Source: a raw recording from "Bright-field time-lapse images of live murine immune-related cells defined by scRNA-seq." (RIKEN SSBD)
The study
The depositors filmed single live mouse cells, then isolated each with an automated cell picker and profiled it by single-cell RNA sequencing, which gave its type. One set covers three cell lines (T cell, leukemia, hematopoietic progenitor), imaged as a mixture (inferred from the file name); another covers primary blood CD4+ T, CD8+ T and B cells.

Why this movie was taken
It is one of many recordings pairing a cell's label-free appearance with its sequencing-defined type; it was not chosen for any event. This cell was assigned to the hematopoietic progenitor line. Greyscale transmitted light, one focal plane, Nikon Ti2-E inverted microscope, 20x objective; brightness is optical contrast and depends on focus, not a reporter. 30 frames, 1 min apart, 0 to 29 min. The field is a 32 x 32 µm crop, enlarged 4x (0.08 µm per pixel as shown), with fixed contrast and no averaging. The crop appears re-centred on the cell in each frame (inferred), so travel cannot be measured. No treatment or stimulus is recorded; medium, temperature and substrate are unknown.

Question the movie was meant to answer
What do the outline, surface and internal texture of a live cell of this type look like over about half an hour, and do they change?

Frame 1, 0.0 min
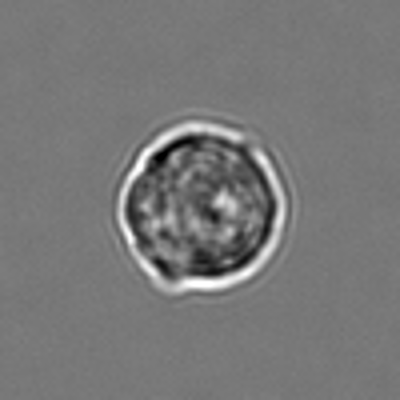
A hematopoietic progenitor is a blood-forming precursor that grows and divides in suspension. Cells of this kind usually pack a large nucleus into a thin layer of cytoplasm containing mitochondria, vesicles and many ribosomes. Beneath the plasma membrane, a cortex of actin and myosin II pulls inward against cytoplasmic pressure and rounds up a weakly attached cell. Where the cortex weakens or detaches from the membrane, pressure can push out a bleb; where actin polymerises, the edge can ruffle or protrude. With no stimulus recorded, the movie probes how much this surface and the contents remodel spontaneously over half an hour, in a cell whose type was assigned afterwards by sequencing.

This cell is now rounded and about 12–13 µm across, with no spread lamella or clear uropod, which suggests that cortical tension dominates over adhesion. Its continuous boundary and dense, well-contrasted interior are consistent with an intact cell. The surface is not perfectly smooth: a low bulge interrupts the lower-left margin and the opposite margin has a faint break in its refractile rim, perhaps small blebs or ruffles, though one frame cannot separate these. The granular interior probably combines organelles with nuclear texture, but no nuclear boundary can be assigned confidently, and nothing identifies condensed chromosomes or a division furrow.

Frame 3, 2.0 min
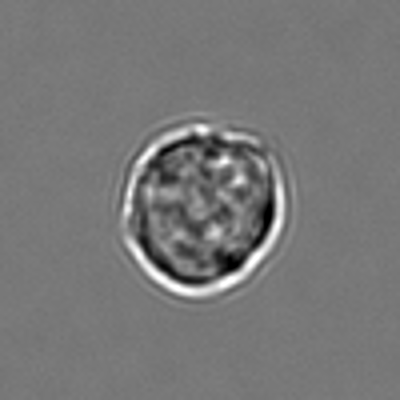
The progenitor's surface is remodelling on a timescale of a minute or less, while the cell as a whole stays rounded and about the same size. The low bulge and the opposite rim break were both gone by 1 min, leaving an almost smooth outline. By 2 min the cell had new irregularities elsewhere: a small notch and knob at the top, a shallow raised segment beside it, and a slight bulge on the left flank.

In other cells, blebs expand for about 10–30 s, then a cortex reforms inside and draws them back over 1–2 min, probably by myosin contraction (PMC4632591). Features seen in a single frame fit the shorter end of that cycle, but small actin-driven ruffles would fit too, and one-minute sampling misses the growth phase.

The contents also shift. A dark spot with a bright border right of centre persisted to 1 min but cannot be recognised at 2 min. Organelles may have moved, but an unanchored cell could equally have rolled or changed focal height, which could also carry surface bumps out of view.

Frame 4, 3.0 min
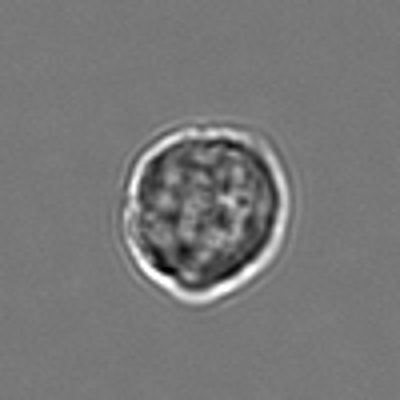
The progenitor is now deforming more broadly, pushing out a blunt bulge at its lower pole while the top settles. The previously rounded lower margin tapers to a low point, with a slight indentation on its left shoulder. Cortical tension is probably uneven here: a weaker patch could yield to cytoplasmic pressure beside a more contracted one. Local actin polymerisation could make the same shape, and the gently sloping sides do not clearly mark a detached-membrane bleb.

The knob at the top has flattened, leaving a shallow dent, whereas the left-flank bulge persists with a doubled rim. Surface features therefore do not all turn over within a minute.

The interior is again rearranged, and a dark spot with a bright border is distinct right of centre. It may be the structure lost from view at 2 min, which would favour rolling or a focal shift over its disappearance, but its identity cannot be proved.

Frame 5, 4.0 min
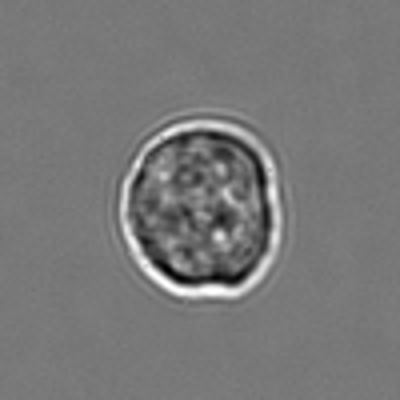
The progenitor has replaced its lower bulge with a broad, shallowly dented margin between two shoulders, while the top has rounded into a smooth dome. A plausible cause is that actin and myosin II reassembled beneath the protruding patch and pulled it in. Overall size has barely changed, so the cytoplasm was probably redistributed, with other parts of the surface yielding, rather than lost. Rolling could also swap one profile for another, and re-centring hides which margin truly moved.

The left-flank bulge has lost its doubled rim and merged into a smooth contour, so it lasted about two minutes at most in view. The right flank is now flatter, with a slight angle above it, suggesting that tension varies around much of the cortex. The lower dent is shallow and one-sided, with no separated chromosomes visible, so it gives no good evidence of a cleavage furrow.

Inside, the dark, bright-bordered spot is again unrecognisable; a bright streak and a round bright spot lie right of centre, their identities unknown.

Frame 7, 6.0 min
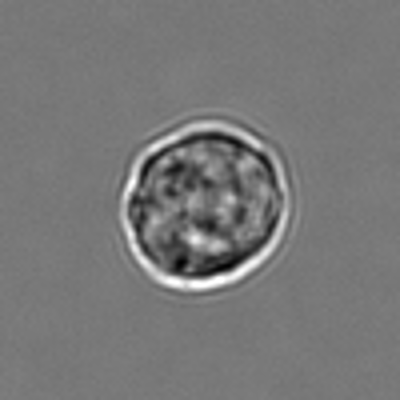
The progenitor keeps shifting where its surface yields and where it holds. By 5 min the lower dent had gone, replaced by a small pointed protrusion with a pale, blurred rim on the lower left, and a notch broke the rim at the upper right. By 6 min that point had merged into a broad, smooth lower margin, so it lasted under two minutes in view, compatible with a small bleb being retracted or a brief actin-driven ruffle. The dent's loss within a minute further weakens the case for a cleavage furrow.

The cell has also gone from slightly elongated to about as wide as tall with a similar projected area, while its upper flanks have flattened into shallow facets. Uneven cortical tension probably redistributes cytoplasm without a sustained front, though rolling could contribute.

Inside, bright patches now lie low in the cell, with a dark spot near the former protrusion. Neither can be traced confidently from 4 min, so organelle transport remains unproven.

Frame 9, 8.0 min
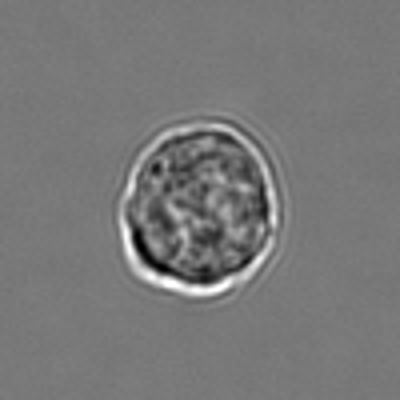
The progenitor's cortex goes from angular to smoother within a minute, so tension and protrusion are still being redistributed locally. At 7 min the cell was polygonal, with flattened facets meeting at corners and a break in the rim on the right flank. The lower-left corner had a pale, soft-edged rim over a fairly uniform grey pocket, as expected if cytoplasm poor in organelles had filled a small bleb, though a ruffle could look similar. A pale protrusion also appeared on that side at 5 min, so the patch may yield repeatedly; rolling makes it uncertain that it is the same membrane.

By 8 min that corner has broadened into a rounded shoulder, and the cell is slightly taller than wide with a similar projected area. Small notches remain on both flanks.

The granules looked finer at 7 min and coarser at 8 min, when a compact dark spot lies near the upper-left edge. Such wholesale changes suit rolling or refocusing better than transport of single organelles.

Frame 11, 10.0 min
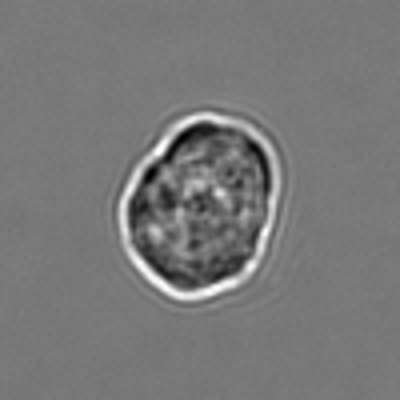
The progenitor is being drawn out along one axis, with its cortex pulling in or holding at the flanks while the ends bulge. At 9 min the left flank swelled below a sharp step, with a thin, pale rim over grainy contents, and the lower margin narrowed to a blunt point. By 10 min that swelling had blended into a smooth, strongly outlined flank, and a distinct indentation lay higher up, beside a domed upper end. The cell is now about 14.5 µm long and 11.5 µm across, its opposite flank flattened or slightly concave, with no loss of projected area.

Uneven actomyosin tension could produce this by squeezing cytoplasm toward the ends. The pale swelling again appeared on the left, as at 5 and 7 min, which adds some support for a repeatedly weak cortical patch. Its blending within a minute suits cortex reassembly beneath a bleb, though a tilted cell could also look longer.

The indentation is shallow and one-sided, with no separated chromosomes visible, so polarisation or division would be premature readings. The granules have rearranged again and cannot be traced individually.

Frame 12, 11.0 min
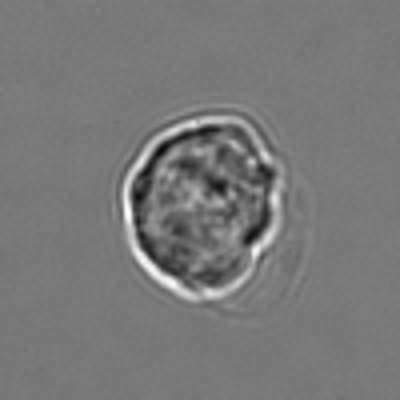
The progenitor's cortical activity is now concentrated on its right side. The flank that was flattened at 10 min has broken into a small knob high up, where the rim weakens, and a sharp notch lower down. Below the notch, a rounded swelling has a thin rim over fairly even grey contents. This fits cytoplasm pushing out a bleb beside a contracted or still-anchored strip of cortex, while the left indentation has relaxed to a slight bend. Similar pale swellings appeared earlier on the left, so either several cortical sites yield or the cell has rolled; the idea of one fixed weak patch is less secure.

A faint arc also stands up to about 4 µm outside this flank. It does not follow the notched outline, so it is unlikely to be this body's own membrane or a simple optical fringe. The background grain weakens in the same frame, most toward the lower edge, as when a second exposure is averaged in. The arc is therefore probably the edge of a cell in that exposure, perhaps this same cell recorded at another moment, and gives no evidence that the progenitor is extending a veil or bleb.

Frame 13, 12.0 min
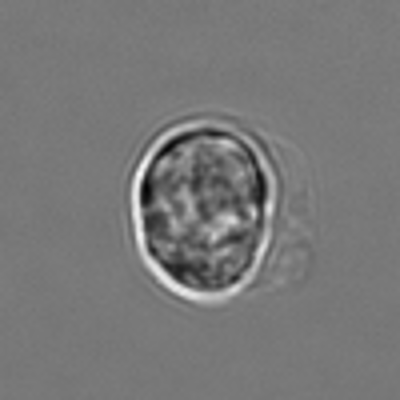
The progenitor has smoothed its main body within a minute. The right-flank knob and notch are gone, and the pale swelling below them has merged into an even oval, leaving a slight angle on that flank. Rapid cortical reassembly and contraction would fit bleb recovery. The body is narrower than a minute ago, about 11 µm across and still about 14 µm long, with a projected area some 8% smaller; tilt or a focal change could cause this without volume loss.

The faint shape on the same side is not shown to be part of this cell. It has changed outline on its own, reaching higher along the flank and enclosing a textured, rounded patch lower down, while the background grain has weakened further. Both changes fit a growing share of a second exposure that contains a cell with its own rim and contents. The progenitor therefore should not be credited with a sheet, ruffle or large bleb here.

Bright patches and dark bands have rearranged inside the main body, again without traceable organelles.

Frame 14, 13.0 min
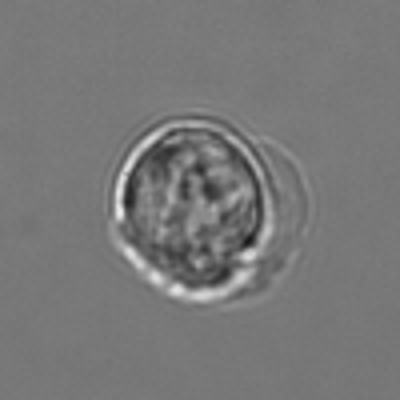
The progenitor has rounded up, probably as cortical tension relaxed from its uneven state: the body is shorter and wider, about 13.5 µm by 12 µm. Its cortex remains locally unstable, with a gap in the rim on the left flank and a beaded lower-left margin. The beads could be small folds or ruffles, and they lie away from the visible part of the faint second outline.

That outline is now a smooth, clearer crescent, up to about 3 µm outside the right flank. It grows clearer as the background grain weakens further, so it still reads best as a cell in a second, overlaid exposure rather than membrane lifted off this cortex. The textured patch seen inside it at 12 min has gone, so the cell in that exposure probably changes its surface too.

A notch and bright spot at the lower right of the main body lie close to where the second rim appears to meet it. They could be a real fold or simply two overlaid rims, so they are weak evidence for a disrupted or tethered cortex.

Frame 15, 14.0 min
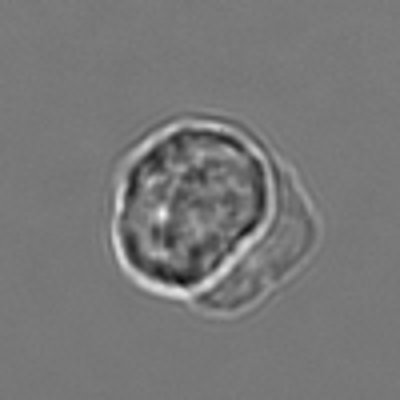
The progenitor's dense body has become oval again, about 14 µm by 11.5 µm, with a flattened lower-right flank behind a continuous rim. The lower-right notch has gone, so nothing suggests a lasting rupture. Uneven cortical tension could flatten one flank and lengthen the cell without changing its projected area, which is the same as a minute ago.

The faint outline alongside now projects about 4 µm, with rounded corners at either end of a nearly straight, slightly indented outer edge and faint grain within. Its contrast has risen as the background grain has weakened, and its visible part would fit a whole cell of about the progenitor's size lying a few micrometres away. It is therefore most likely a faceted cell in a second exposure, not a lamella, a large bleb or a sign of early adhesion by the dense body. No neighbour lay anywhere in the field at 9 min, and this outline appeared on top of the cell instead of approaching it. It may therefore be the progenitor itself, recorded again after it had moved and changed shape.

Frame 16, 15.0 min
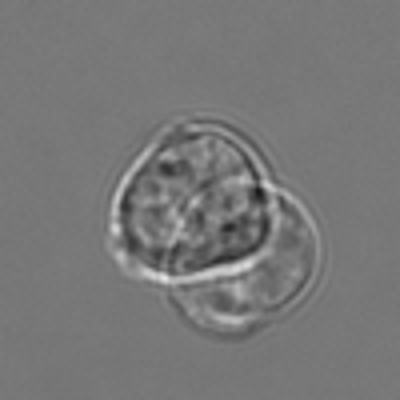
The progenitor now appears twice, most likely because one cell was recorded in two overlaid exposures about 5 µm apart. The faint outer outline has become smoothly convex, and a fine line continues from both junctions through the granular interior. The line completes a contour roughly 12 µm across, so it is the far edge of a second whole cell image, not a fold or a nuclear boundary. The original body remains about 12.5 µm across, whereas a bleb this large should have drained it.

The two images differ in surface detail. The first has a broad, flattened lower margin and small bumps at its lower left, with a largely continuous rim and no sign of rupture. The second carries a bright-rimmed lobe at its lower end, perhaps a fold or secondary bulge. If both show one cell, its cortex changed between the exposures, as the single-outline frames would lead one to expect. A real neighbour passing over or under it is less likely, because no cell was seen arriving and the background grain is weakened far from both outlines.

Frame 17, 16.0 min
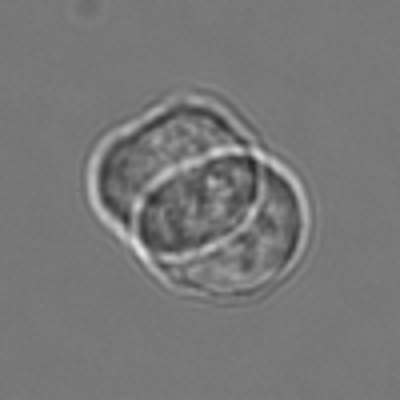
The progenitor is now seen at two positions about 5 µm apart, with the two images carrying similar weight. Two complete outlines, each between about 11 and 14 µm across, cross at two points. The lens between them is shared projected area, since its borders continue as the outer margins; it is neither a nucleus nor a daughter cell. The background grain has fallen to half its usual variance, the value expected when two independent exposures are averaged equally. Real overlap of two cells would not change grain in empty medium, so contact or stacking is not needed to explain the scene.

The second image's lower lobe has smoothed into its margin, and it is now elongated, about 14 µm by 11 µm. The first image has broadened, with a shallow upper-left dent. Both therefore show cortex still deforming. One cell recorded twice is the simplest account, because no neighbour was seen arriving, but its identity in both exposures cannot be proved. Nothing here tests adhesion between cells.

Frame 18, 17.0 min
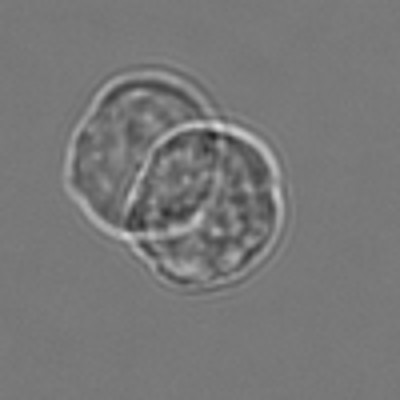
The progenitor still appears in two overlaid exposures, so the wider spacing between its outlines is not two cells sliding apart. The centres lie about 6 µm apart, roughly 1 µm more than at 16 min, and the shared lens has narrowed. This fits a cell that moved, or was displaced, a little farther between the two exposures; a registration error could add to it. The background grain remains near its minimum, and neither outline is drawn toward the other at the crossings.

Each image shows a somewhat different cortical state. In the upper-left image the shallow dent has gone and the cell is a dome about 12–13 µm across, as if tension had evened out. In the lower-right image one side has straightened, the far flank carries a small notch, and the contents look more coarsely granular. If both are the same cell, these differences arose in the interval between exposures, whose length is not recorded.

The re-centring now follows the lower-right image, whose share has overtaken the other's. That change of target need not mean a change of cell.

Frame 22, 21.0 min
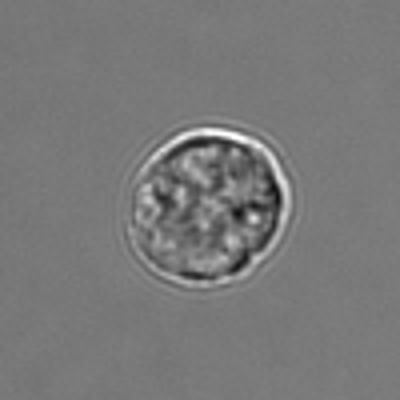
The progenitor returns to view as a single cell, because the earlier of its two overlaid images fades out; no second cell lyses or leaves. The upper-left outline dims almost in place from 18 min, is only an arc at 20 min and has gone at 21 min, without rupture or debris. Over the same minutes the lower-right image gains contrast and the background grain returns to normal, recovering first toward the lower edge, where it also weakened first. Such a graded change suits a cell crossing the blended seam between neighbouring image tiles. The outlines are thus most likely one cell recorded at two nearby positions, although the record does not prove its identity across the seam.

The remaining cell is intact, about 12–13 µm across, and its cortex still remodels. It was faceted at 19 min, then pushed out a blunt lower point by 20 min that was gone a minute later, leaving a rounded outline with a small lower-right notch. Local cortical yielding followed by actomyosin recovery would fit, though rolling might contribute. Its rim is now dimmer along the lower left, where it was brighter before the seam, so rim strength there is not a guide to cortical state.

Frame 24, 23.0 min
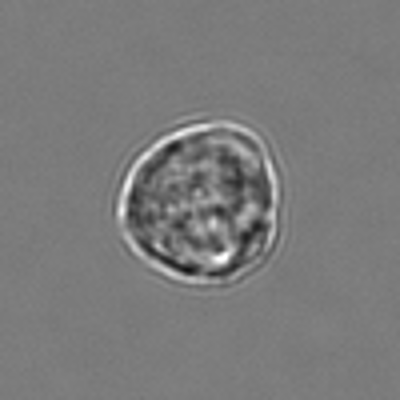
The cell is still yielding and recovering at small cortical sites while holding its overall size at about 12–13 µm. By 22 min the lower-right notch had smoothed out, but the rim broke sharply at the top beside a flattened, pale upper-left margin. By 23 min the top rim is continuous again, so the break was probably a brief fold or the edge of a small bleb rather than a membrane rupture.

The outline is now faceted, with a blunt left corner and a straighter right flank, as uneven actomyosin tension would produce. At the lower right, a dark band beside a bright spot separates a shallow pocket from the granular interior. This could be a new bleb with persisting cortex at its base, but a surface fold would look similar. The pocket's weak rim adds little, because the lower margin has looked dim since 20 min whatever its shape.

Granules cannot be matched between frames, so rolling may still carry different surface into view. No second outline returns and the background grain stays normal, so these shape changes can be read from one exposure.

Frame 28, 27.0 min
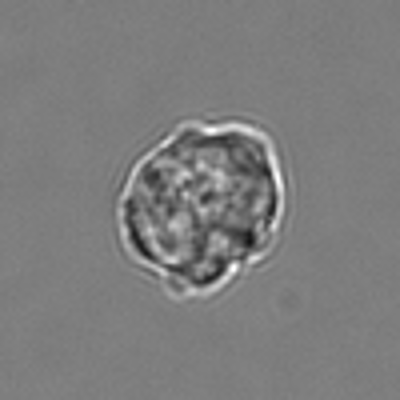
The cell's cortex has shifted from gentle faceting to sharper, smaller-scale deformation. At 24 min the lower-right pocket was no longer in place, but a slit-like double edge and a bright spot lay at the lower pole; the same fold may have shifted round as the cell rolled, or a new one formed. By 25 min the outline was a nearly smooth oval. At 26 min it became a polygon of straight facets, as uneven actomyosin tension might produce. A minute later the upper margin was dented beside a knob, and the lower pole bulged between indentations.

On the left of that pole sits a bud under 2 µm wide, thin-rimmed and evenly grey, with a dark band at its base. It is the clearest bleb candidate here: membrane apparently pushed out by pressure, with cytoplasm poor in organelles, while cortex probably persists beneath. The cell remains about 13 µm across, so there is no shrinkage to suggest apoptosis.

At 26 min, a fine curved line bounded a rounded, coarsely textured region, perhaps the nucleus or a surface fold. It is not recognisable at 27 min, so focus or rolling leaves its identity open.

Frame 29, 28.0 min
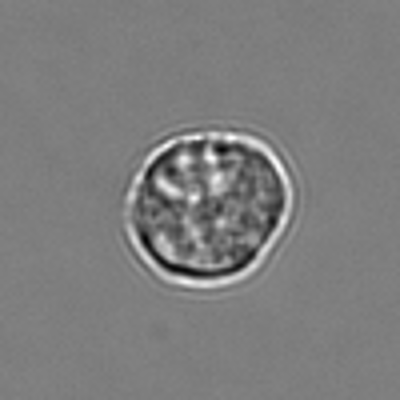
The cell has recovered an even, rounded shape within a minute, probably because actin and myosin II reassembled beneath the yielding patches and cortical tension evened out. The thin-rimmed bud, the lower bulge and the indentations beside it are all gone, as are the upper dent and knob. The bud appeared only at 27 min, so it lasted under two minutes in view, which strengthens the bleb reading, although its retraction was not captured.

The cell is now about 13 µm wide and 12 µm tall, shorter than a minute ago but no narrower. Its contents were therefore probably drawn back in and redistributed, and the continuous rim argues against rupture. Only slight beading at the top and a straighter lower-right flank remain.

Bright spots and a rod about 2–3 µm long now stand out in the upper-left interior, above finer granules. They could be organelles or surface folds seen face-on; if folds, rolling may have carried some of the roughness out of profile.

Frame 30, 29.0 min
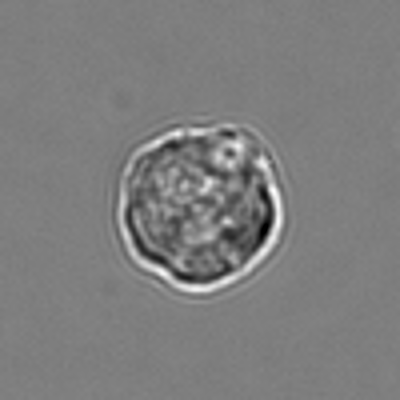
The cell's evenly rounded state lasted no more than a couple of minutes: its cortex is yielding again at the upper right and pulling in at the lower left. Across about 4 µm of the upper-right margin, the strong rim gives way to a faint, thin-edged cap, as if pressure were lifting membrane where the cortex has weakened. A low bleb fits, but a ruffle or tilted fold could look similar. The lower-left dent probably marks locally higher tension. The cell remains about 13 µm across, with no sign of sustained volume loss.

Beneath the cap lies a dark spot in a bright ring, perhaps a vesicle or a small bulge seen face-on. The rod and bright spots from 28 min cannot be recognised, so rolling or refocusing remains likely.

The movie therefore ends with repeated minute-scale surface remodelling around a roughly round form, without division or lasting polarity. The doubled outlines at 11–20 min came from overlaid exposures, and the cell before and after them is probably the same one, although the frames alone cannot prove it.

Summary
A rounded blood progenitor balances cytoplasmic pressure against a contractile actin–myosin cortex, so uneven tension or weak membrane attachment can dent, facet or bleb its surface. Those molecules were unlabelled, so their role here is inferred. From 0 to 9 min, the cell formed and lost bulges, notches and facets, often within one or two minutes, while remaining about 12–13 µm across. It lengthened to about 14–14.5 µm at 10–12 min and was rounder at 13 min, with little net change in projected area.

From about 10–11 to 20 min a second outline faded in as the first faded out. This was not a bleb, a lamella or a meeting of two cells. Background grain far from the cell fell to half its normal variance at 16 min and then recovered, as expected when two exposures are averaged. No neighbour had approached, so the outlines most likely show one cell recorded at two positions about 5–7 µm apart. From 21 to 29 min the cell kept remodelling: a bud at 27 min was gone at 28 min, and a faint cap appeared at 29 min. No division or lasting polarity was seen.

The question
The movie answers well for outline and surface, and partly for texture. The cell is rounded, with a mostly continuous rim, small irregularities and a dense, granular interior (0, 8, 21 and 29 min). Its outline and surface change clearly within a minute, while its overall size changes little: compare 2–8 min and 26–29 min. The interior pattern also changes, but no organelle or nucleus can be followed, and rolling or refocusing could explain much of this. Rim brightness is a poor guide to the cortex: the lower margin was the brighter side at 0–12 min but the dimmer one at 20–25 min, whatever the cell's shape. Frames from about 13 to 19 min mix two exposures and should not be used to measure one outline. Two other recordings of this line also show mainly rounded cells with changing bumps and facets. A T-line cell looked broadly similar in outline, whereas a leukemia-line cell stayed elongated and polar. Surface remodelling is thus not unique to progenitors, and so few cells cannot define a type.

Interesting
1. Small, thin-rimmed, organelle-poor swellings come and go, most clearly the bud at 27 min. They could be pressure-driven blebs; in other cells these expand for 10–30 s and retract over 1–2 min (PMC4632591). Confidence is moderate, because ruffles or rolling remain possible. Imaging every few seconds with membrane and F-actin labels, with and without myosin II inhibition, would test this.

2. The cell lengthened at 10–12 min and was rounder at 13 min. This could be a pulse of uneven contraction or a brief, failed polarisation. Confidence is low, since a tilted cell could look the same and the dominant outline was oval again at 14 min. Three-dimensional imaging with a myosin reporter would separate shape change from tilt.

3. The overlay hints that this round cell was travelling. The mix of exposures is graded across the field and shifts steadily from 11 to 19 min, as if the cell crossed a stitched seam at very roughly 10–15 µm per minute. With no lamella or uropod, passive drift or rolling would be more likely than crawling, and rolling would help explain the untraceable granules. Confidence that exposures were blended is high; confidence in the speed is low. Uncropped tiles and stage positions would settle both, and confirm that one cell was followed throughout.

